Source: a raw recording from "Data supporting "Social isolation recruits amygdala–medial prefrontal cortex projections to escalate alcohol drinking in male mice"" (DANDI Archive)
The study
The authors image neurons of the basolateral amygdala (BLA) or medial prefrontal cortex in male mice, before or during social isolation, in a cued two-bottle drinking task and a resident-intruder task. They ask how isolation and the amygdala-prefrontal pathway affect alcohol drinking and neural responses to alcohol and social contact.

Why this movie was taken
It is one of many recordings, from a pre-isolation session with 15% alcohol versus water, and was not selected for its content. It covers trial 21 of 30 in freely moving mouse Cohort9-M5-3 (P82). The BLA is imaged by head-mounted one-photon miniscope through a GRIN lens; GCaMP7f brightens when a neuron is active. Left: background-filtered fluorescence. Right: rise above each pixel's 25th percentile in this clip (a difference, not dF/F). The clip runs 0 to 59.7 s in 200 frames, about 0.3 s apart, each averaging 3 raw frames. A cue light at 9.8 s signals about a minute of access to both bottles, so the clip ends before that minute is over. Alcohol licks: 6 from 13.7 to 14.3 s, 1 at 43.3 s, 2 from 47.9 to 48.0 s; no water licks recorded. Contrast is fixed within the movie; no motion or bleaching correction was added; scale is not recorded; the image may be rotated or mirrored.

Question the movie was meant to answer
Does BLA fluorescence change around the cue or the alcohol licks, and if so, when and where in the field?

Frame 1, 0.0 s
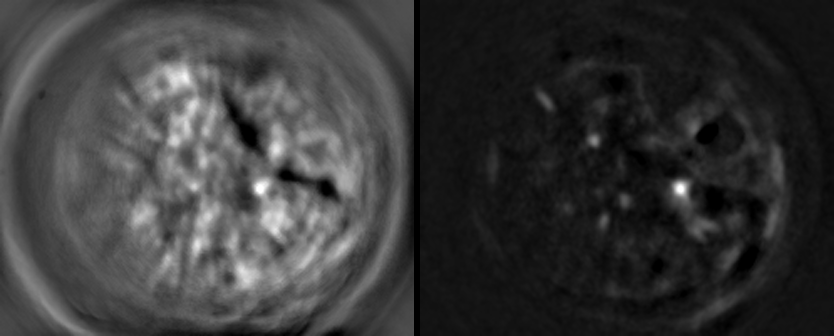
The basolateral amygdala is made up mostly of glutamatergic principal neurons, held in check by local GABAergic interneurons. In other work, its principal cells fire sparsely and form mixed ensembles that assign value to cues and outcomes, partly through projections to prefrontal cortex. Spikes let calcium in through voltage-gated channels, and GCaMP7f brightens as it binds that calcium, then usually fades over roughly a second or so, so a glow reports recent firing rather than single spikes. This trial asks whether these neurons respond to a light announcing access to the bottles, or to the alcohol licks that follow.

Nearly ten seconds before the cue, the population is mostly quiet, with one neuron strongly active: a compact, soma-sized spot beside the dark, branching blood vessel stands far above its own baseline. A fainter forked patch nearby could be its dendrites, neighbouring cells or out-of-focus neuropil; one frame cannot tell. A few other small spots are weakly raised, suggesting low ongoing activity unrelated to this trial's cue or drinking. The mottled tissue elsewhere is resting and out-of-focus fluorescence, not evidence of firing. Dark patches beside the vessel lie below their own baseline for the clip, as cells that are active through most of it would look while quiet; slight brain movement is a likelier cause of paired dark and bright bands at the lens rim.

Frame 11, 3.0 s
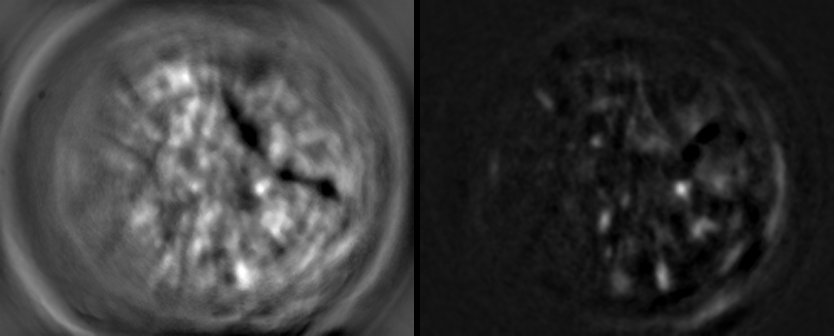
Activity is passing from one small set of BLA neurons to another while most of the population stays quiet. The neuron beside the vessel dims gradually, losing only about a sixth of its signal in three seconds. GCaMP7f can fade by half in about 0.3 s in another preparation [PMC10060165], so the cell is either still firing or clearing its calcium unusually slowly. Meanwhile a small elongated spot toward the field's centre jumps near 2 s, and another near the lens rim climbs through the interval; both are probably other cells starting to fire. The forked patch strengthens early while the bright soma does not, which makes it less likely to be that cell's dendrites.

Because the cue is still almost seven seconds away, this turnover is baseline activity that any cue response must exceed. The whole field shifts slightly near 1.5 s, but by far less than a cell's width, too little to create the rim-side spot. The dark patch at the vessel bend deepens gradually instead, as a neuron falling quiet would.

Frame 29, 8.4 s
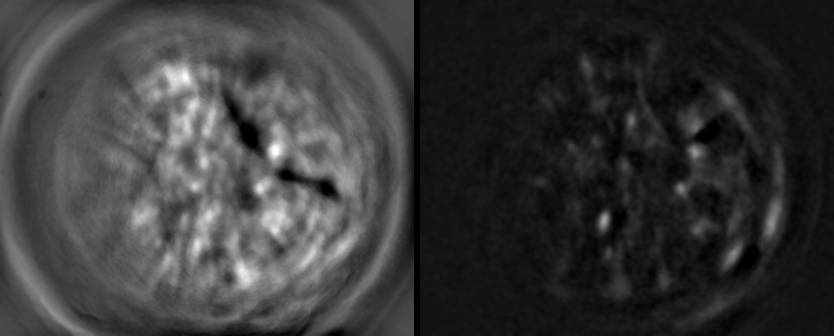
The active set keeps turning over before the cue, and several cells switch on between about 6 and 9 s. The neuron beside the vessel declines over several seconds, as do the rim-side spot and forked patch. Such slow fading could mean firing that tapers off or slow clearance of calcium; because several sites share it, the fade alone does not show continued firing. The elongated spot toward the centre steps up again near 5.4 s and then declines smoothly, so it probably fired a second burst on top of the first. A small spot near the vessel's upper arm switches on between 6.0 and 6.6 s.

The newest change is a compact, soma-sized spot where the vessel bends: it lies well below its baseline until about 6.3 s, climbs steadily from 6.6 s and stands clearly above it at 8.4 s. It is probably a neuron starting to fire, and the dark patch here was that same cell while quiet. With the cue still 1.4 s away, this rise cannot be a response to it.

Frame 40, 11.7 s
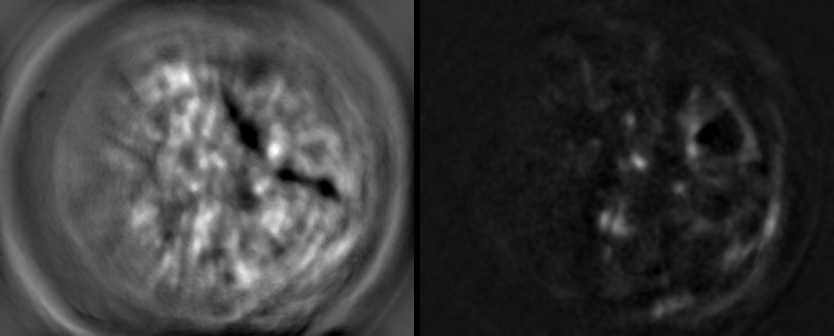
The BLA shows no population-wide response to the cue in its first two seconds, and the cell with the closest timing starts before it. One compact spot in the field's centre is faintly raised by 9.3 s, half a second before the 9.8 s cue, and climbs to a peak near 11.7 s. The cue cannot have started this neuron's rise. Most of the climb follows the light, which could have strengthened it, but the mouse orienting or moving, or chance turnover like that seen earlier, fits as well. It cannot be a response to alcohol, as the first lick is at 13.7 s.

A second recruit, beside the elongated spot, also starts early: it is faint at 9.0 s, clear at 9.6 s and highest near 10.2 s. The vessel-bend spot peaks near 9.0 s and declines, while the elongated spot dims slowly. A small elongated site on the rim side of the vessel's upper arm begins to rise only at about 11.1 s, over a second after the cue. The dark area beside the vessel is tissue below its usual level in this clip, which need not mean inhibition.

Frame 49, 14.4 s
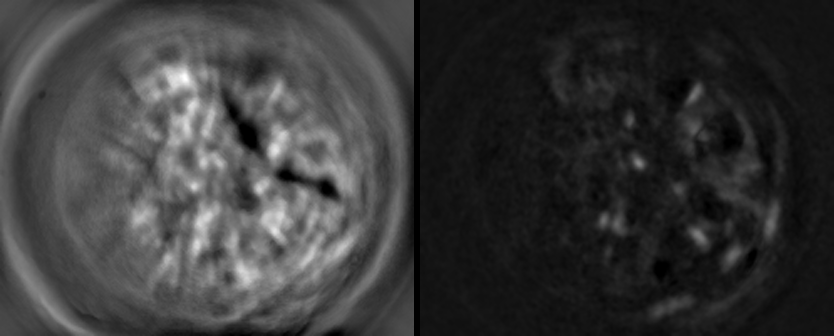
The BLA still shows no population-wide response as drinking begins, but at least three local sites rise before the first lick. An elongated spot between the vessel's lower arm and the lens rim starts to climb near 12.6 s, sharpens by 13.5 s and brightens through the 13.7 to 14.3 s bout. A small elongated site on the rim side of the upper arm rises from about 11.1 s and levels off near 13.5 s, and part of the dark area beside the vessel bend brightens steadily from about 12.9 s. If these are neurons, their firing began during approach or anticipation, or with movement, so alcohol's taste cannot have started it, although licking could have sustained it.

Tissue shift is a weak explanation for these compact sites, because the field moves by only a fraction of a cell's width. It could still account for the faint line beside the vessel's lower arm.

The central neuron that rose around the cue dims only slightly. The pair of spots below it fades more, a decline already under way before drinking.

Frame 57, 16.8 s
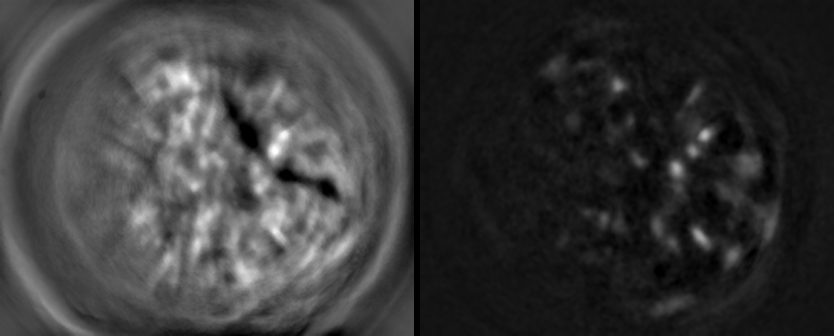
A group of BLA neurons becomes active during and just after the drinking bout, making this the clearest multi-cell change so far, though most of the field stays quiet. A compact site on the centre side of the upper arm starts at about 14.4 s, as licking ends, and peaks near 15.6 s. Another on the centre-facing side of the vessel bend starts near 14.7 s. The neuron at the bend itself fires again from about 15.9 s, 1.6 s after the last lick. The site on the rim side of the bend also reaches its peak now, but it has been climbing since about 12.9 s, before any lick, so taste did not recruit it.

The later onsets suit a response to alcohol taste or to having drunk, but leaving the spout, moving or chance turnover could also explain them: as many cells switched on in the three seconds around 8 s, before the cue. Staggered timing argues against one brain shift. The elongated lower-arm site peaks near 16.2 s, beyond the licks, while the central neuron fades.

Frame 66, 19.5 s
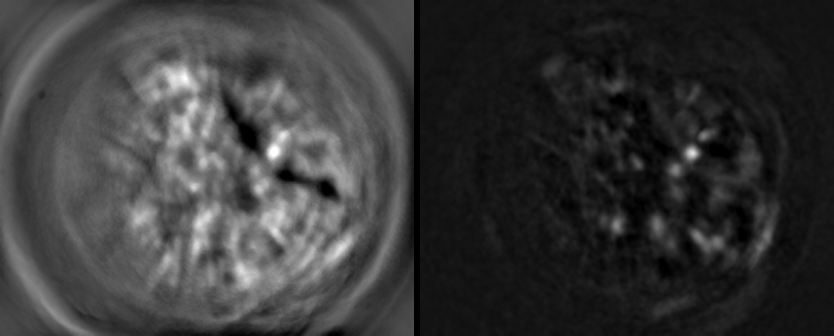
Activity at the vessel bend is shifting between neighbouring neurons rather than fading as a group. The middle neuron, which began to rise near 15.9 s, climbs through the interval to a peak near 18.6 s and stays bright, so it fires repeatedly for about three seconds. The spots on either side dim gradually from about 17.4 s, as they would once their firing slows or stops. A compact spot rising while its neighbours fall is not what movement would produce.

The middle neuron's peak comes over four seconds after the last lick, but its rise began only about 1.6 s after it. That is late for a simple, brief taste response, yet compatible with lasting post-drinking activity; behaviour away from the spout or chance turnover also remain possible. The elongated lower-arm site dims while a neighbouring patch brightens beside it from 17.7 s, probably another cell. The small lower-centre spot that rose around the cue fires again between 17.4 and 18.6 s. Streaks toward the centre and along the rim reflect a slight tissue shift, too small to explain these compact gains.

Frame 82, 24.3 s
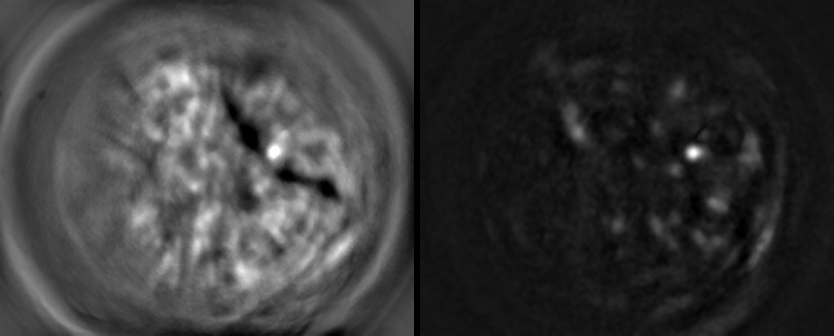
The neuron at the vessel bend probably fires a second burst long after drinking has stopped. Its signal sags from 19.5 to 21.0 s, then climbs by 21.9 s to its brightest near 23 s, easing only slightly by 24.3 s. This dip and rebound points to renewed firing. The second rise is less than half the size of the first; it reaches a higher level only because it builds on calcium signal that had not yet cleared. It starts nearly seven seconds after the last lick, so a direct taste response is unlikely; behaviour away from the spout, internal state or spontaneous firing fit better. Its two neighbours dim meanwhile, which argues against a shared brightness change or simple tissue shift.

The lower-field sites also fade, while other sites take over: one beyond the upper arm builds slowly and is clear by 21.9 s, a compact spot near the lower arm is clear by 23.7 s, and an elongated patch on the far side of the upper arm brightens sharply from about 23.7 s. These are probably other cells starting to fire.

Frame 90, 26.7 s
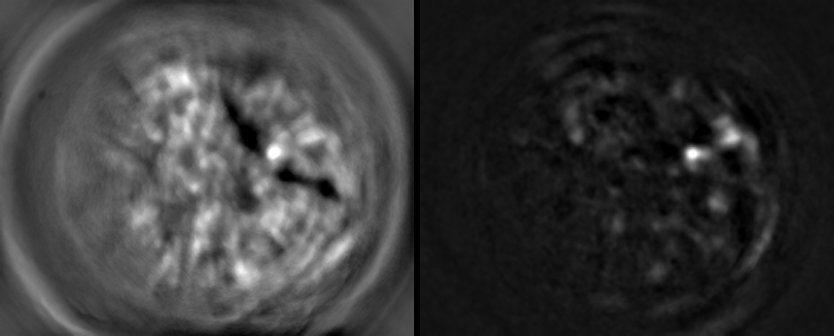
The BLA neuron at the vessel bend probably keeps firing as activity appears in tissue between it and the lens rim. A patch there is faint at 25.2 s, clearer by 25.8 s and bright and forked by 26.4 to 26.7 s. This climb suggests calcium building up through repeated firing, probably in more than one cell or in neuropil given the irregular shape. The bend neuron meanwhile holds near its earlier level, although its signal sagged within two seconds during its last pause, and gains a shoulder toward that patch, probably a neighbouring cell or a process.

The dark wedge between them is where the rim-side bend cell lit up around the first bout; its signal has now decayed to baseline, so the wedge need not mean displaced tissue. The mottling that abruptly appears across the upper field at 26.7 s does reflect a brief shift, but the forked patch started earlier and is far brighter than such a shift could make it. Its onset more than 10 s after the last lick argues against a direct taste response; spontaneous activity or unseen behaviour fits better.

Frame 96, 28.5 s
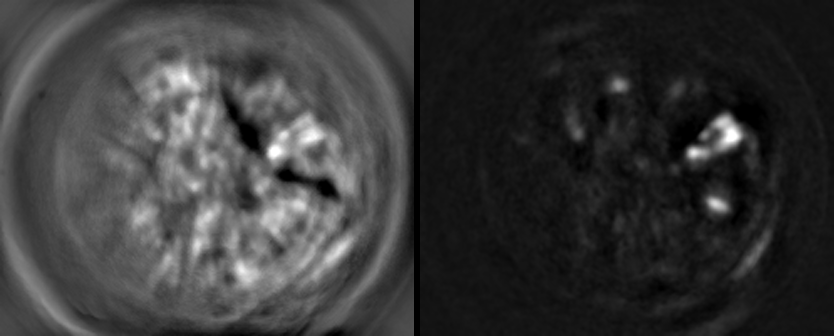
Activity in the BLA is building into a local cluster, probably several neurons firing together between the vessel bend and the lens rim. The forked patch brightens to about 28.2 s and stays high, while a small spot emerges on its vessel side from about 27.0 s, so the active sites now partly surround a dim centre. This partial ring is much larger than the bend neuron's spot, suggesting several cells or active neuropil. Its vessel-side spot is about where the rim-side bend cell rose before and during the first bout, so that cell is probably firing again. The bend neuron dims by 28.5 s as its neighbours brighten.

The compact site below the vessel's lower arm also climbs steadily, as repeated firing would produce. In the upper field, the site that switched on as the first bout ended fires again from 27.9 s. It does so about 14 s after the last lick, which shows that it does not need drinking and weakens its link to alcohol. The upper-field mottling fades by 27.3 s while these sites keep rising, making movement a poor explanation for them.

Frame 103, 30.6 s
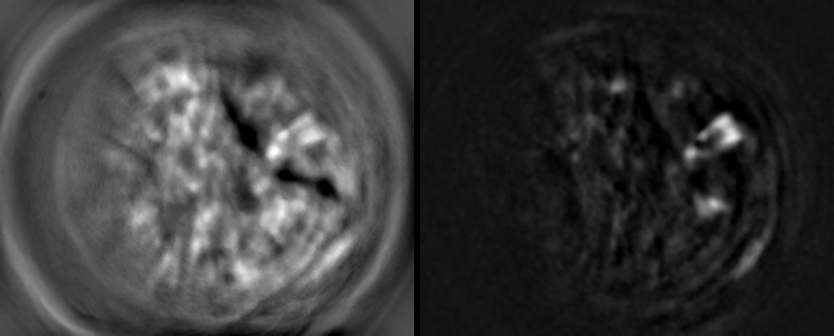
The BLA cluster between the vessel bend and the lens rim stays bright for another two seconds, without recruiting the wider population. Its parts do not behave alike: the upper edge and the vessel-side cell keep brightening until about 29.7 s, so they are still firing, while the rim-side part is past its peak and slowly declining. Most sites in this field have faded over several seconds, so that decline fits either tapering firing or slow calcium clearance. The bend neuron continues to dim, suggesting that its burst is winding down separately from the cluster. The upper-field cell weakens from about 29 s, and the elongated patch beyond the upper arm has lost about half its peak.

Below the lower arm, the compact site fades as a dimmer patch appears on its centre-facing side by 30.0 s and becomes clearer by 30.3 s. A neighbouring cell may be starting to fire as the first declines. Fine streaks spread across the field at 30.3 to 30.6 s, as the brain shifts sideways, rather than from widespread firing; the patch begins before they become strong.

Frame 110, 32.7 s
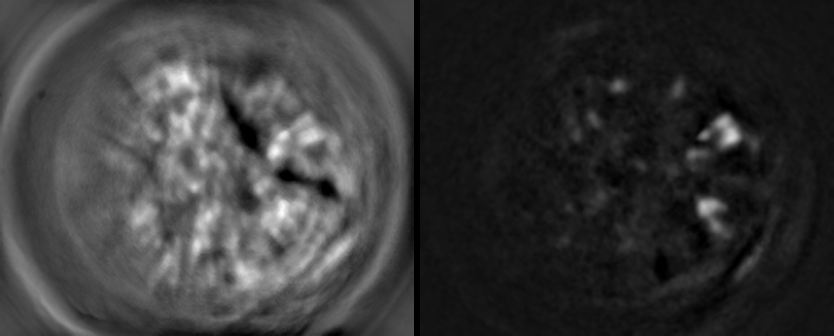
Activity below the vessel's lower arm passes from one probable BLA neuron to its neighbour. The centre-facing patch that was dim at 30.3 s matches the original compact site by 31.2 s and outshines it from 31.8 s, while that site shrinks to a fainter shoulder. The widespread streaks vanish between 30.9 and 31.2 s, as expected of brain movement, yet the patch keeps rising, so I now favour a newly firing cell over displaced tissue. A tail then grows from it toward the lens rim, faint at 32.1 s and clear by 32.7 s. This could be a third cell or a process.

The partial ring fades smoothly and slowly in all its parts, with no fresh rise, so its cells may have slowed or stopped firing while their calcium clears. The bend neuron fades to a weak smear. Two small spots toward the upper centre appear by 31.8 s, probably weakly active cells. With drinking over 17 s past and the next lick over 10 s away, this looks like ongoing local turnover.

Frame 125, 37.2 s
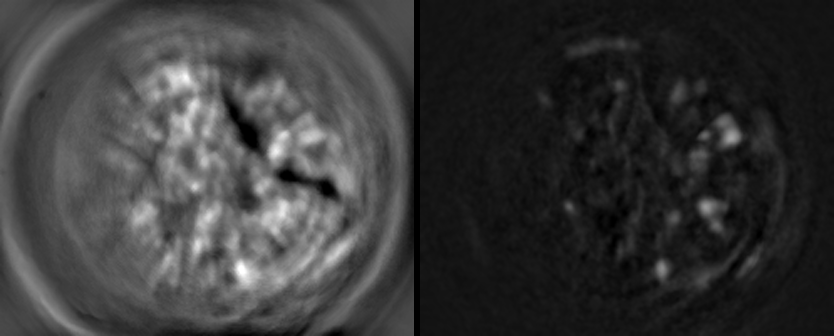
The BLA's active set keeps turning over locally, as a site near the lower lens rim becomes active. It lies below baseline at 32.7 s, shows a faint patch by 34.2 s, and becomes a compact spot by 35.7 s that is brighter still at 36.6 s and stays high. This suggests calcium building up through repeated firing. The place overlaps the rim-side spot that was active in the first few seconds, so the same cell or a close neighbour is probably firing again, and its dark start fits a quiet cell. A rim band and fine line near the vessel's upper arm, appearing from about 34.8 s, do suggest a slight tissue shift.

Below the lower arm, the tail sharpens into its own spot by 33.6 s, favouring a third cell over a process, then fades along with its brighter neighbour. The partial ring also fades slowly and smoothly, which does not require continued firing, since isolated cells elsewhere in this field have faded just as slowly.

With the next lick six seconds away, nothing ties this turnover to drinking, though unseen behaviour could drive it.

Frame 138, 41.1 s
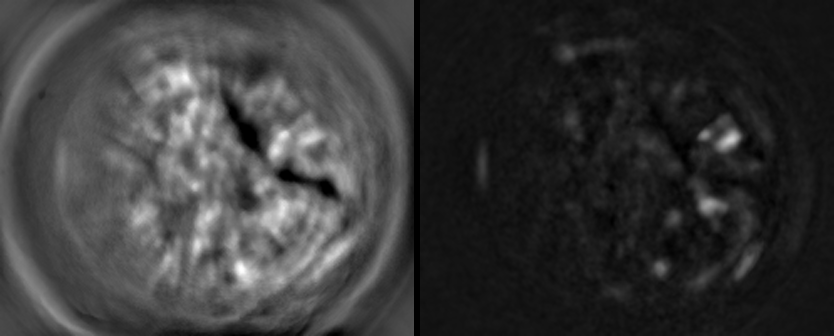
Two sets of BLA neurons change in opposite directions as the next lick, at 43.3 s, approaches. The probable neuron near the lower lens rim stays bright until about 37.8 s and then dims steadily, and the third cell below the vessel's lower arm nearly disappears, so both have probably reduced their firing. A small site on the centre-facing side of that group peaks near 37.8 to 38.4 s and also fades. In the partial ring, signal eases until 39.9 s, then the rim-side part brightens by 40.5 s and the small vessel-side spot recovers by 41.1 s. That rebound suggests renewed firing, possibly during approach or anticipation, though similar turnover occurred without drinking.

Movement limits this reading: from 39.9 s the bright line beside the vessel's upper arm gives way to a dark one, while a streak forms at the lower arm and rim bands brighten. Tissue shift could therefore reshape the ring's edges, but it explains the earlier, gradual fading less well.

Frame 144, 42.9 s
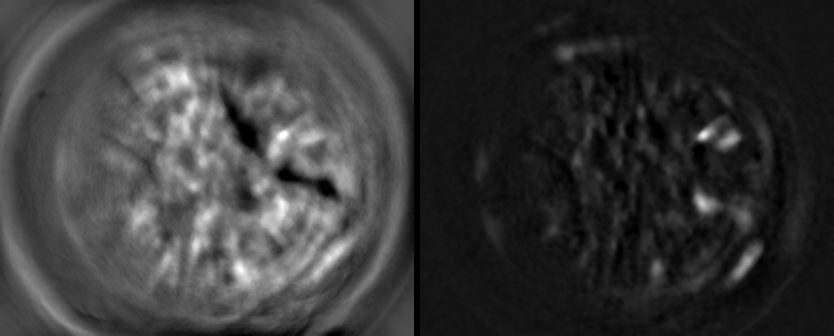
Several BLA cells around the ring and lower arm build up activity over the two seconds or so before the 43.3 s lick, while most of the field stays quiet. The ring's vessel-side cell climbs steadily from about 40.5 s and outshines the rim-side part by 42.9 s, as that part dims slightly. Below the lower arm, the bright cell on the centre-facing side strengthens from about 41.4 s, and a patch on its rim side grows from about 41 s. A compact spot on the centre side of the upper arm, silent until now, emerges from 42.6 s. None of this can be a response to the coming lick's taste; approach, anticipation, movement or chance fit.

Fine streaks also appear abruptly across the centre of the field at 42.0 s, with dark and bright patches interleaved. They reflect the brain shifting sideways, perhaps as the mouse approaches the spout, and not widespread firing. The shift is a small fraction of a cell's width, too little to produce the ring and lower-arm gains, which began before it. The dark patch deepening beside the ring is the bend neuron's own site as its signal fades. The smaller centre-facing site and the lower-rim neuron keep fading.

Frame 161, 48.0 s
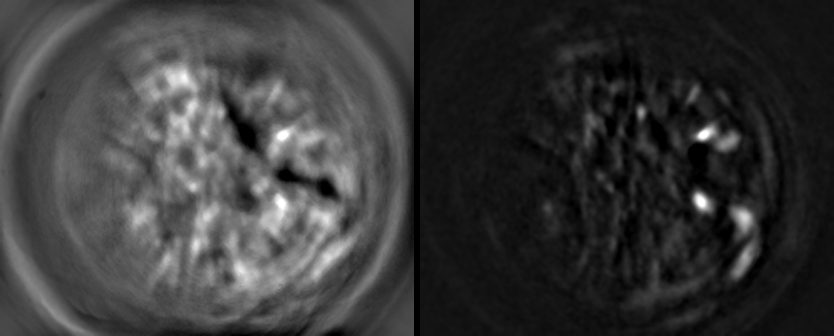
A few BLA neurons keep brightening through the single alcohol lick at 43.3 s, with no population-wide response. The ring's vessel-side cell, already rising before the lick, climbs until about 46.5 s and stays high, while its rim-side partner dims slightly. The patch on the rim side of the lower-arm cell also started earlier and climbs to about 48 s. Taste therefore started neither rise, though drinking could have prolonged them. One site does start after the lick: the upper-field cell that switched on as the first bout ended fires again from about 44.1 s, 0.8 s after the lick. It also fired near 28 s without drinking, so the match may be chance.

Other cells gain before the 47.9 s licks. The lower-arm cell pauses from 43.5 s and climbs again from 46.8 s, the spot on the centre side of the upper arm steps up a second time by 47.1 s, and the elongated site on that arm's rim side, which also rose before the first bout, climbs from about 45 s. Recurrence before licks suits approach, anticipation or movement, but not taste. The streaks nearly vanish by 46.2 s while the bright sites persist. The dark wedge beside the ring is the quiet bend neuron. The lower-rim neuron has faded.

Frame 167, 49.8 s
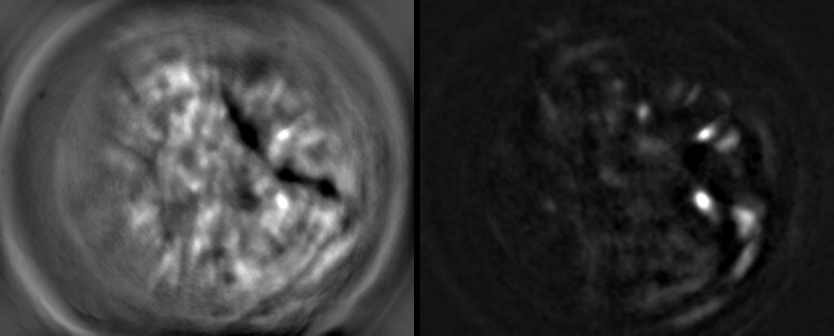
The BLA still shows no population-wide response in the nearly two seconds after the 47.9 to 48.0 s licks; the clearest local gain is in a cell that was already active. The lower-arm neuron, rising since about 46.8 s, strengthens to 49.8 s. Because the widespread streaks largely vanish between 48.6 and 48.9 s while this signal persists and grows, I now think movement is a weaker explanation for its gain. Renewed firing is likely; alcohol taste or licking could have prolonged it, but it had begun more than a second before the licks. The upper-field cell that fired soon after both earlier bouts shows no new rise this time, so it does not respond reliably to drinking.

The ring's vessel-side cell and the upper-arm spot each lose about a quarter of their signal, suggesting that their firing is slowing, while the rim-side partner changes little. Two faint patches toward the field's centre emerge from about 49.2 s, one clearer by 49.8 s. Their delay of over a second allows a weak post-lick response, but out-of-focus neuropil or chance turnover fits equally well.

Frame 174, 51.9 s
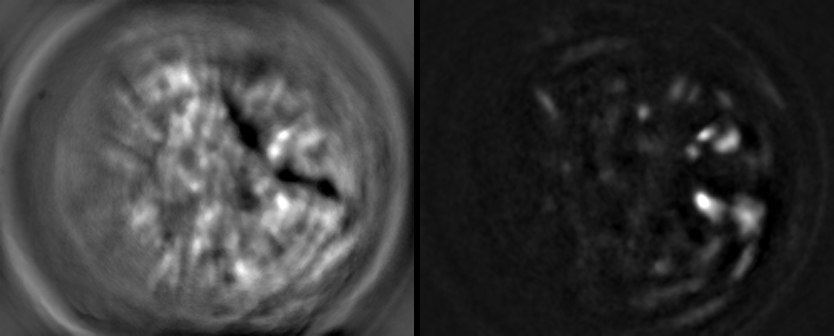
Activity passes between neighbouring BLA neurons about two to four seconds after the last lick, still without population-wide recruitment. In the ring, the vessel-side cell dims while its rim-side partner brightens from about 50.7 s, probably because one is firing less and the other more. The lower-arm neuron stays bright and gains a shoulder toward the rim, clear by 51.3 s. This lies where the first compact cell of that group was active near 28 s, rather than at the third cell's site, so that first cell is probably firing again.

The neuron at the vessel bend also fires again. Its site, the dark wedge of earlier frames, begins to brighten at 49.8 s, is visible as a spot by 51.0 s and strengthens to 51.9 s. It starts about 1.8 s after the last lick, close to its 1.6 s delay after the first bout. That fits a post-drinking response, but the cell stayed silent after the single lick at 43.3 s and has fired at other times without drinking, so unseen behaviour or chance turnover fits too. The two faint central patches fade, so they add little evidence for a lick response.

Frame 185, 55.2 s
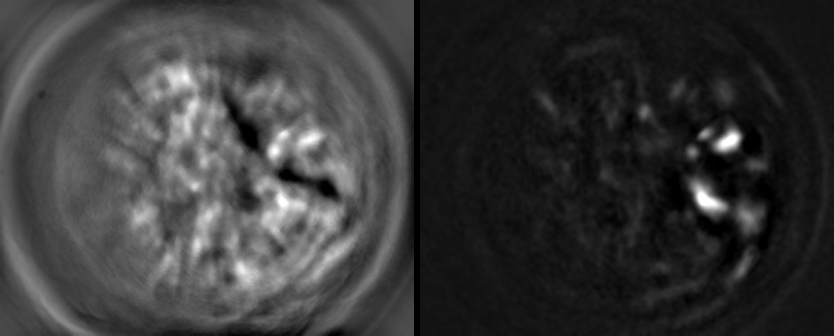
The ring's handover between neurons continues four to seven seconds after the last lick, still without population-wide recruitment. The rim-side partner brightens steadily until 55.2 s, while the vessel-side cell fades, probably because one fires more as the other falls silent. The bend neuron peaks near 53.1 to 53.4 s and then dims, consistent with a burst winding down.

Below the vessel's lower arm, the bright neuron holds a nearly flat level instead of fading, so it probably keeps firing, while signal spreads to both sides of it: a tail toward the bend appears by 53.4 s, and the rim-side shoulder steps up again and is much brighter by 55.2 s. The shoulder fits the first compact cell of this group, while the third cell's site stays at baseline. The tail could be a process or another cell; it climbs too far for the slight tissue shift alone. Dark patches deepen beside this group and the ring from about 54.0 s. They could be cells at rest or dark surrounds left by the background filter around very bright cells, rather than inhibition. The delay favours ongoing local activity or unseen behaviour over a direct taste response.

